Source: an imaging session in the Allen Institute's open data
# Moving gratings quiet most interneurons in one mouse's visual cortex and set them pulsing four times a second

The inhibitory neurons in this patch of primary visual cortex were, judged by their inferred spiking, about twice as active in front of an empty grey screen as during a series of moving stripes. Strong, fast stripes pushed 84% of them down. A minority of 7%, lying mostly in the deeper half of the imaged tissue, did the opposite, and its activity mirrored that of the majority from one stimulus to the next.

The stripes also started a rhythm. While the mouse sat still, nearly every interneuron pulsed in step with the others at about 4 Hz. The pulse quickened as contrast rose. It all but vanished when the mouse ran, and also under the stimulus that best drove the deep minority. These observations come from one hour in one animal, and the mechanisms offered for them are inferences.

## The circuit and the experiment

Cortical interneurons release GABA, and they inhibit one another as well as the excitatory pyramidal cells. From other work, parvalbumin (PV) cells closely track local pyramidal activity. Somatostatin (SST) cells favour large stimuli and inhibit most cell classes except their own. Cells containing vasoactive intestinal peptide (VIP) mainly inhibit SST cells (Dipoppa and colleagues, 2018, Neuron). A stimulus that excites one class can therefore silence another.

This seven-month-old male mouse expressed the calcium indicator jGCaMP8s in inhibitory neurons of all classes, with no label to tell the classes apart. A two-photon microscope followed 539 cell bodies in eight planes, each 400 µm wide, from 33 to 358 µm deep. That spans roughly layer 1 to the border of layer 4. Activity is given as ΔF/F, the percentage by which a cell's fluorescence exceeds its baseline, and changes in it are given in percentage points. The mesh of inhibitory axons and dendrites between the cells, the neuropil, gave its own signal, which was subtracted from the cells unless stated.

The mouse belonged to a study of learning, but on this day it had no task. It watched 1,092 drifting gratings in eight directions, each lasting two seconds and followed by one second of grey. Some blocks varied contrast from 5% to 80% at a drift rate of 1 Hz. Others varied drift rate from 1 to 15 Hz at 80% contrast. Six minutes of grey screen divided the session in two. The mouse ran only 3% of the time, and responses below describe the still animal unless running is mentioned.

The cells' responses place every grating 20 seconds after its logged time, and that timing is used here. The contrast, drift rate and direction of each trial were inferred from the order of its numbered label, an order that the cells' tuning supports. No pupil or eye record was available.

## Most interneurons were busiest with nothing to see

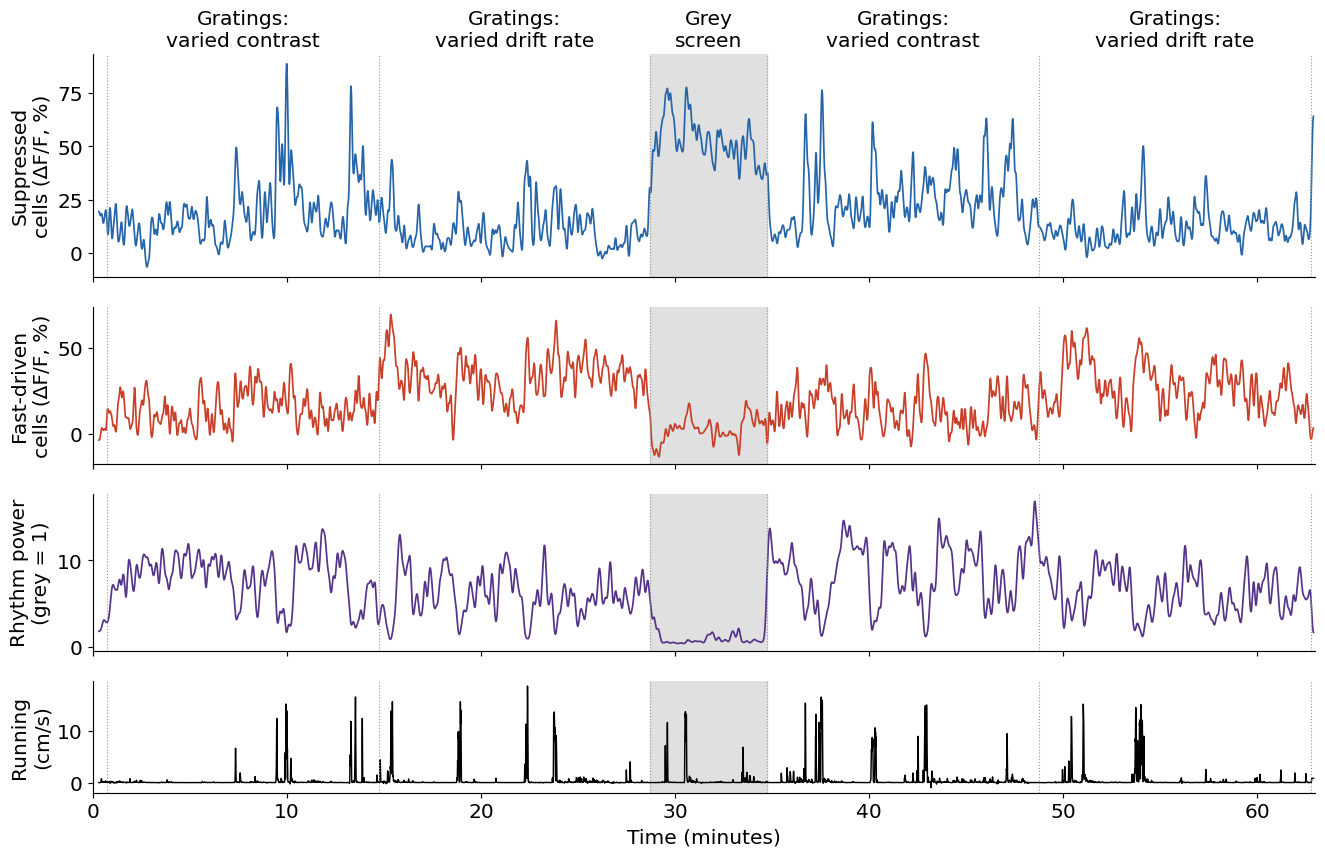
The figure follows two opposing sets of cells, defined in the next section, through the hour, together with the rhythm and the running. When the gratings stopped, most cells climbed to a plateau. Mean activity over all cells was 41% during the long grey period and 14% during the grating blocks, and 78% of cells were more active in grey. The climb was largely complete within ten seconds, and activity fell back about as quickly when the gratings returned. Baseline is not silence, so these values are not a ratio of firing rates. Spiking inferred from the calcium signals differed about twofold.

The mouse ran no more during grey than at other times. Slow drift of the recording does not fit either, because the change reversed on cue and the focus moved by less than 3 µm. Without neuropil subtraction, 84% of cells were still brighter in grey.

Brief gaps gave an independent test. Now and then a grating was left out of the sequence. In the 17 such gaps when the mouse was still, mean activity rose from 14% to 31% within the time the grating would have occupied. Gratings of only 5% or 10% contrast held it at 16% and 19%. Thus a faint grating could appear to excite cells, compared with the moment before it, while keeping them well below the level they would have reached without it.

The 25 seconds before the very first grating are ambiguous. Activity there read only 15%, but against the baseline of the rest of the hour it was 42%, an early brightness that could be either firing or unbleached indicator. The plateau may therefore still be partly a rebound from long stimulation, or may depend on alertness. It sagged over the six minutes, from a peak near 55% around bouts of running to 38%. The simplest reading is that these cells have a strong standing drive, which patterned vision holds in check.

## Fast gratings suppressed the many and drove a deep few

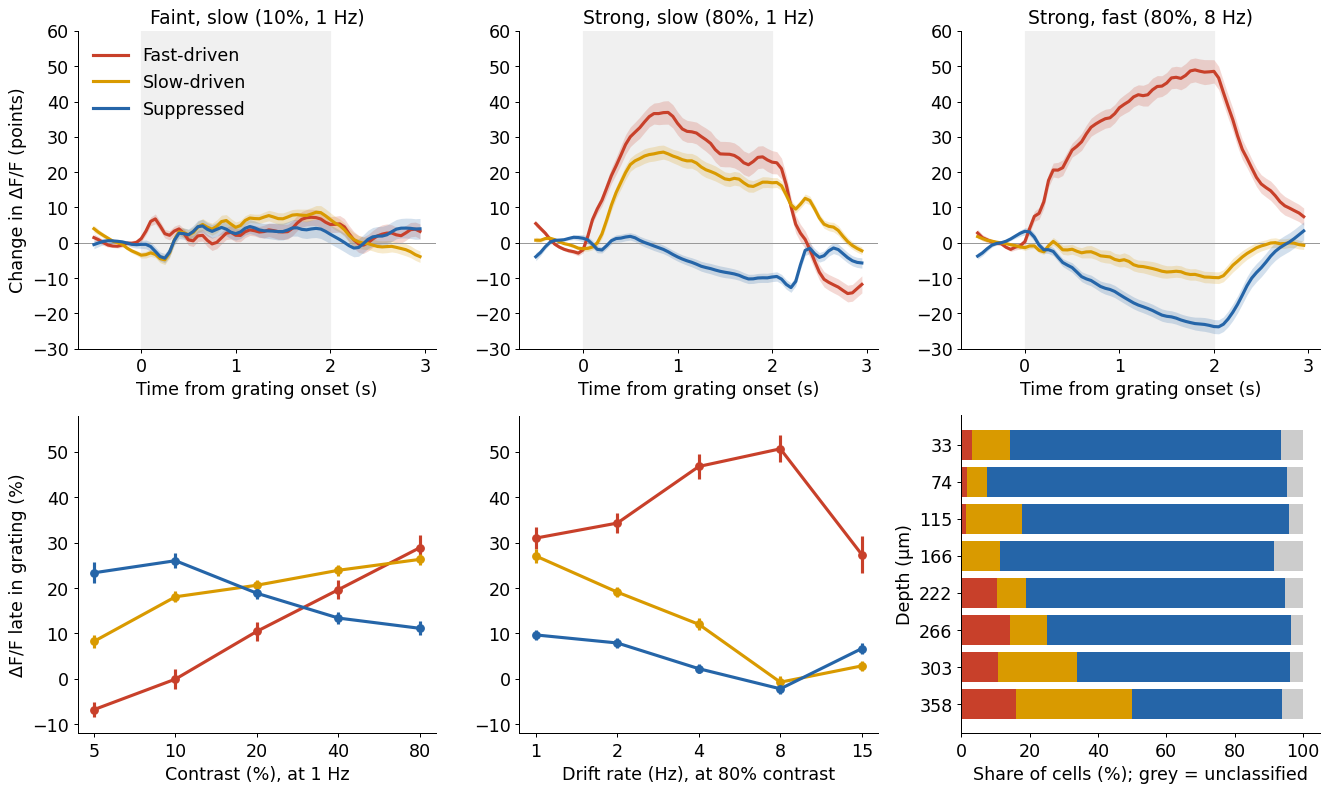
Gratings drifting at 8 Hz divided the population most sharply. They significantly suppressed 451 cells (84%) and excited 37 (7%); in inferred spiking the shares were 57% and 10%. Strong gratings at 1 Hz were less one-sided, suppressing 52% and exciting 21%. Each cell's response to 8 Hz was nearly the same in the two halves of the session (a correlation of 0.97 across cells).

These responses define three working groups. The 37 fast-driven cells were excited at 8 Hz, and most of them at 1 Hz too. Another 83 slow-driven cells were excited at 1 Hz but not at 8 Hz, where 60 of them were pushed down. The 391 suppressed cells fell at 8 Hz and were not excited by strong slow gratings. That leaves 28 unclassified. The groups shade into one another and are not proven cell types. The curves in the figure show second-half responses of cells sorted on the first half alone.

Depth mattered. Fast-driven cells made up 12% of the cells below 200 µm and only 1.5% of those above. Slow-driven cells were commonest in the two deepest planes. Suppression itself changed with depth: among suppressed cells, strong slow gratings lowered activity by 14 points in the top three planes but by only 4 points in the bottom three. At 8 Hz both fell heavily, by 20 and 23 points. Slow gratings thus quieted mainly the superficial interneurons, whereas fast ones quieted the whole imaged depth.

Suppression was probably abrupt. Fluorescence took about 0.65 seconds to fall halfway, but it fell as calcium does when firing stops, and inferred spiking reached its floor within about 0.2 seconds. Darkening of the tissue by blood is unlikely to be the main cause. Intermingled cells moved in opposite directions, and suppression had half lifted about 0.35 seconds after the grating ended. The size of the minority is less certain. It numbered 19 cells with no neuropil subtraction and 50 with full subtraction, while at least 421 cells were suppressed either way.

So much suppression is unexpected. In molecularly identified interneurons shown half-second gratings, most subclasses were predominantly excited, and only the Sncg subclass was uniformly suppressed (Bugeon and colleagues, 2022, Nature). Longer gratings do not explain the difference, since 8 Hz gratings cut inferred spiking in 60% of cells within the first half second. The stripes here were nearly four times as wide, and the most suppressive ones drifted faster, which may matter more.

## The minority mirrored the majority

As contrast rose from 5% to 80%, fast-driven cells climbed from −7% to 29%, while suppressed cells fell from 23% to 11%. Raising the drift rate to 8 Hz took the minority to 51% and the majority to −2%. At 15 Hz both turned back. Across the ten combinations of contrast and drift rate, the two groups correlated at −0.97, on trials that played no part in sorting them. The relation stayed negative without neuropil subtraction (−0.68).

This resembles the known opposition between VIP cells, which favour faint gratings and are suppressed by strong ones, and SST cells, which have the complementary contrast tuning (Millman and colleagues, 2020, eLife). A reasonable guess is that the fast-driven cells are SST cells that inhibit the other interneurons. The suppressed group is too large to be VIP cells alone, and probably includes layer 1 cells and PV cells. Those could lose activity twice over, through direct inhibition and through loss of excitation from inhibited pyramidal cells.

Single trials give this idea only weak support. Among repeats of the same fast grating, a stronger minority response went with a lower majority (a correlation of −0.41). But the relation was absent in the contrast blocks (−0.05), and it turned positive without neuropil subtraction. The mirror image across stimuli is solid. That one group causes the other's fall is not shown, and both could be following excitatory input that was not recorded.

## Gratings set off a shared 4 Hz rhythm

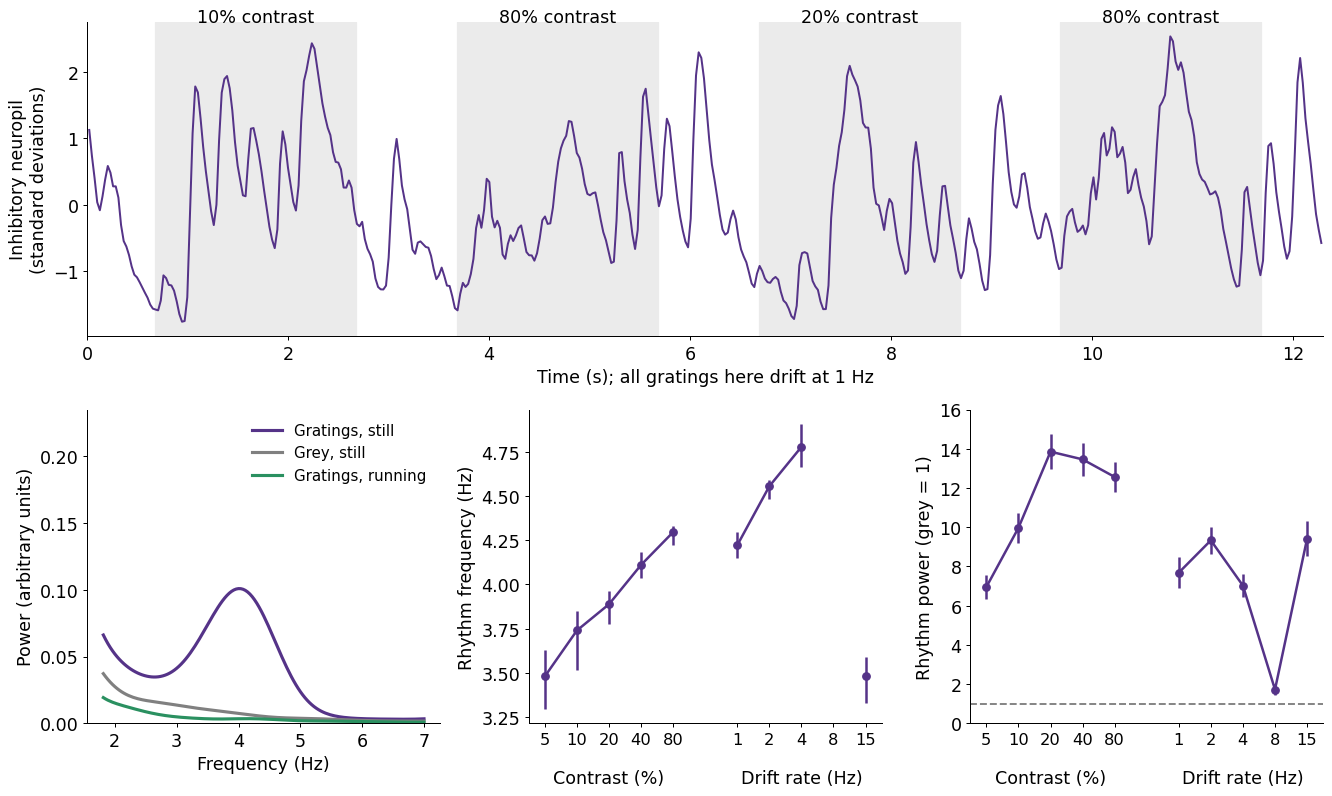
The inhibitory network did not respond smoothly. On single trials it broke into trains of pulses, clearest in the neuropil and shown at the top of the figure. During grating blocks, neuropil power between 3 and 5.5 Hz was eight times its level in grey. In the averaged signal of all cell bodies it was four times the grey level. Bouts lasting over half a second came about 14 times a minute, with a median length of 0.8 seconds. When a grating was left out, power returned to the grey level.

Almost every cell took part, though weakly. In 97% of cells, activity was locked to the rhythm measured in other planes, beyond what time-shifted comparisons produced. The typical swing was about 3 points either side of the mean, and it was larger below 200 µm (4 to 5 points) than above (2 to 3). All eight depths rose and fell within about 15 milliseconds of one another. Fast-driven and suppressed cells, opposed over seconds, pulsed nearly together on this faster scale.

The rhythm was not a copy of the passing stripes, since 1 Hz gratings produced it, and the end of a strong one set off a further burst. Brain movement is a poor explanation, since running removed it. Nor was it merely neuropil light leaking into the cells, since in 90% of them the swing was larger at the cell body than around it. A grating's onset set the timing of the first pulses, but later pulses drifted out of step from trial to trial, so that an average over trials hides most of them.

Visually evoked 3–5 Hz oscillations are known in the membrane potential of mouse visual cortex neurons, where they reduce responsiveness (Einstein and colleagues, 2017, Journal of Neuroscience). They have been tied to the loop between thalamus and cortex (Nestvogel and McCormick, 2022, Neuron). The rhythm here is probably the same phenomenon, and a common thalamic beat would explain why opposing groups share its phase. Familiar stimuli promote similar oscillations (Gao, Lim and Chubykin, 2021, Journal of Neuroscience), but one session cannot show whether experience contributed in this mouse.

## The stimulus set the pace of the rhythm

The rhythm's frequency rose by about 0.2 Hz with each doubling of contrast. It was 3.5, 3.7, 3.9, 4.1 and 4.3 Hz at contrasts of 5, 10, 20, 40 and 80%. Faster drift raised it further, to about 4.6 Hz for 2 Hz gratings and 4.8 Hz for 4 Hz gratings. Even a stimulus close to the network's own frequency therefore failed to set the dominant beat. The two halves of the session agreed to within about 0.2 Hz.

At 8 Hz the rhythm collapsed to a remnant near 5 Hz. Its power was only 1.7 times the grey level, against 7 to 14 times for the other nine combinations of contrast and drift rate. At 15 Hz it returned in strength at a slow 3.5 Hz, as though that grating were a faint one.

The rhythm may be a cycle of bursts and silences, in which stronger sustained input shortens each silence until the pauses disappear and activity becomes steady. On this view 8 Hz gratings gave the strongest sustained input, while 15 Hz gratings were too fast to drive the pathway well. The fit is incomplete, because 15 Hz gratings, unlike faint ones, still suppressed 75% of cells and drove the minority.

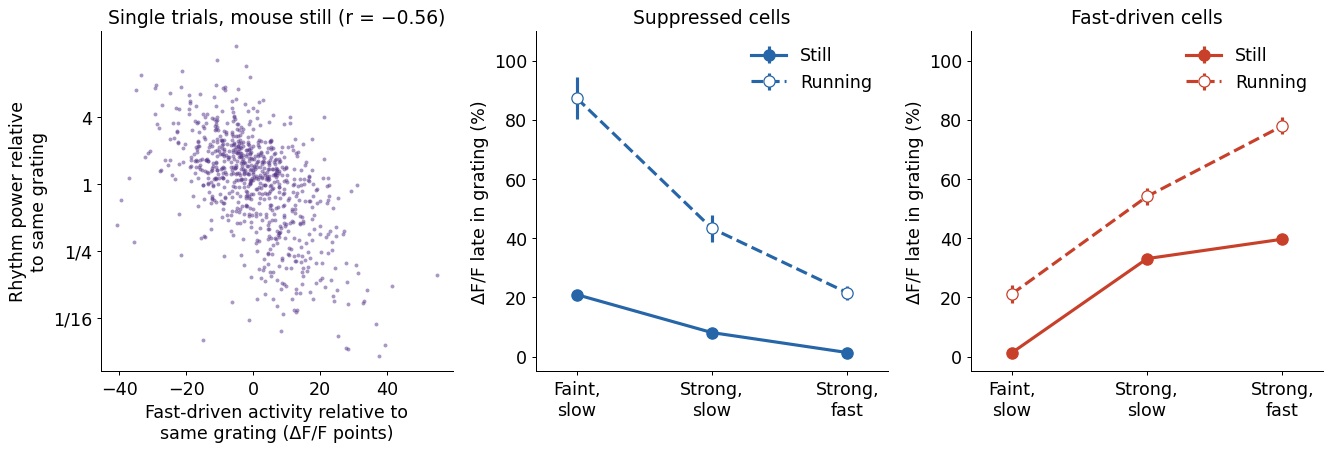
The fast-driven cells tracked the loss of the rhythm. Across 772 still trials, they were more active on the repeats of a given grating when the rhythm was weaker (left panel). The correlation was −0.56, where shifted trial sequences stayed within ±0.07. It held after allowing for small wheel movements, time in the session and the majority's activity (−0.52), and more weakly without neuropil subtraction (−0.35). These cells may damp the rhythm, its silences may interrupt their firing, or unmeasured arousal may move both. They cannot be its sole controller, because their response and the rhythm both grew as contrast rose from 5% to 20%.

## Running lifted both sides and removed the rhythm

The mouse ran during 50 gratings, in 18 bouts. Compared with still trials of the same contrast and drift rate, mean activity was 36 points higher. Running significantly raised activity in 88% of cells and lowered it in 3%, with similar gains at all depths. Rhythm power fell about fifteenfold, to below its level in grey. This differs from the report by Einstein and colleagues that the oscillation was similarly likely at high and low arousal.

Which group gained more depended on the stimulus (middle and right panels). During fast gratings (4 to 15 Hz) it was the minority, which rose from 40% to 78% while suppressed cells rose from 1% to 22%. During faint gratings it was the majority, which rose from 21% to 87% while the minority gained about 20 points, although those figures rest on nine running trials. Strong gratings still held the majority far below that level.

A simple scheme in which running excites VIP cells and thereby silences SST cells would not produce this, if the minority are SST cells. The result fits the finding that running enhances SST responses to large stimuli (Dipoppa and colleagues, 2018). Stronger thalamic input and neuromodulation are the likely causes. It also suggests that the grey-screen plateau was more than arousal, because running raised both groups, whereas grey left the minority low.

## The groups fluctuated differently and carried different information

Interneurons shared much of their trial-to-trial variability. With the average response to each grating removed, pairs correlated at 0.19, against zero for shifted trials. Distance hardly mattered: within a plane, cells under 50 µm apart correlated at 0.24 and cells over 300 µm apart at 0.21. Group membership mattered more. Fast-driven pairs correlated at 0.29 and suppressed pairs at 0.27, but mixed pairs at −0.04. Without neuropil subtraction mixed pairs were still the lowest, but far from independent (0.52, 0.42 and 0.28). A weaker pattern in grey (0.17, 0.15 and 0.01) hints that the groups draw on different inputs even with nothing to see, though it relied on the subtraction. Unmeasured arousal probably supplies part of the shared variability.

The typical cell was neither silent nor highly selective. Its sparseness across the 80 gratings was 0.43, on a scale where 0 means equal activity for all and 1 means activity for only one. Large calcium transients came about four times a minute and were about 70 points high and 1.3 seconds wide, so they probably reflect many spikes each.

Even so, the driven cells carried detailed information. The direction of strong slow gratings affected 86% of fast-driven cells, 98% of slow-driven cells and at most about half of suppressed cells. Driven cells mainly signalled the orientation of the stripes, responding almost equally to opposite directions on average. The 37 fast-driven cells alone identified which of eight directions had been shown on 84% of held-out trials, where chance is 12.5%. Equal numbers of slow-driven and suppressed cells managed 70% and 44%, all suppressed cells together about 80%, and the whole population 91%. The driven cells probably pool selected, similarly tuned inputs, while the majority receives a broader signal about stimulus strength and the animal's state.

Fewer active interneurons need not mean less inhibition of pyramidal cells, which were not imaged. Strong motion shifted activity in this mouse, and perhaps the source of inhibition, from a large, weakly tuned population spread through all depths to a small, deeper and more selective one. Molecular identification of those few cells would be the most direct test of the SST interpretation.

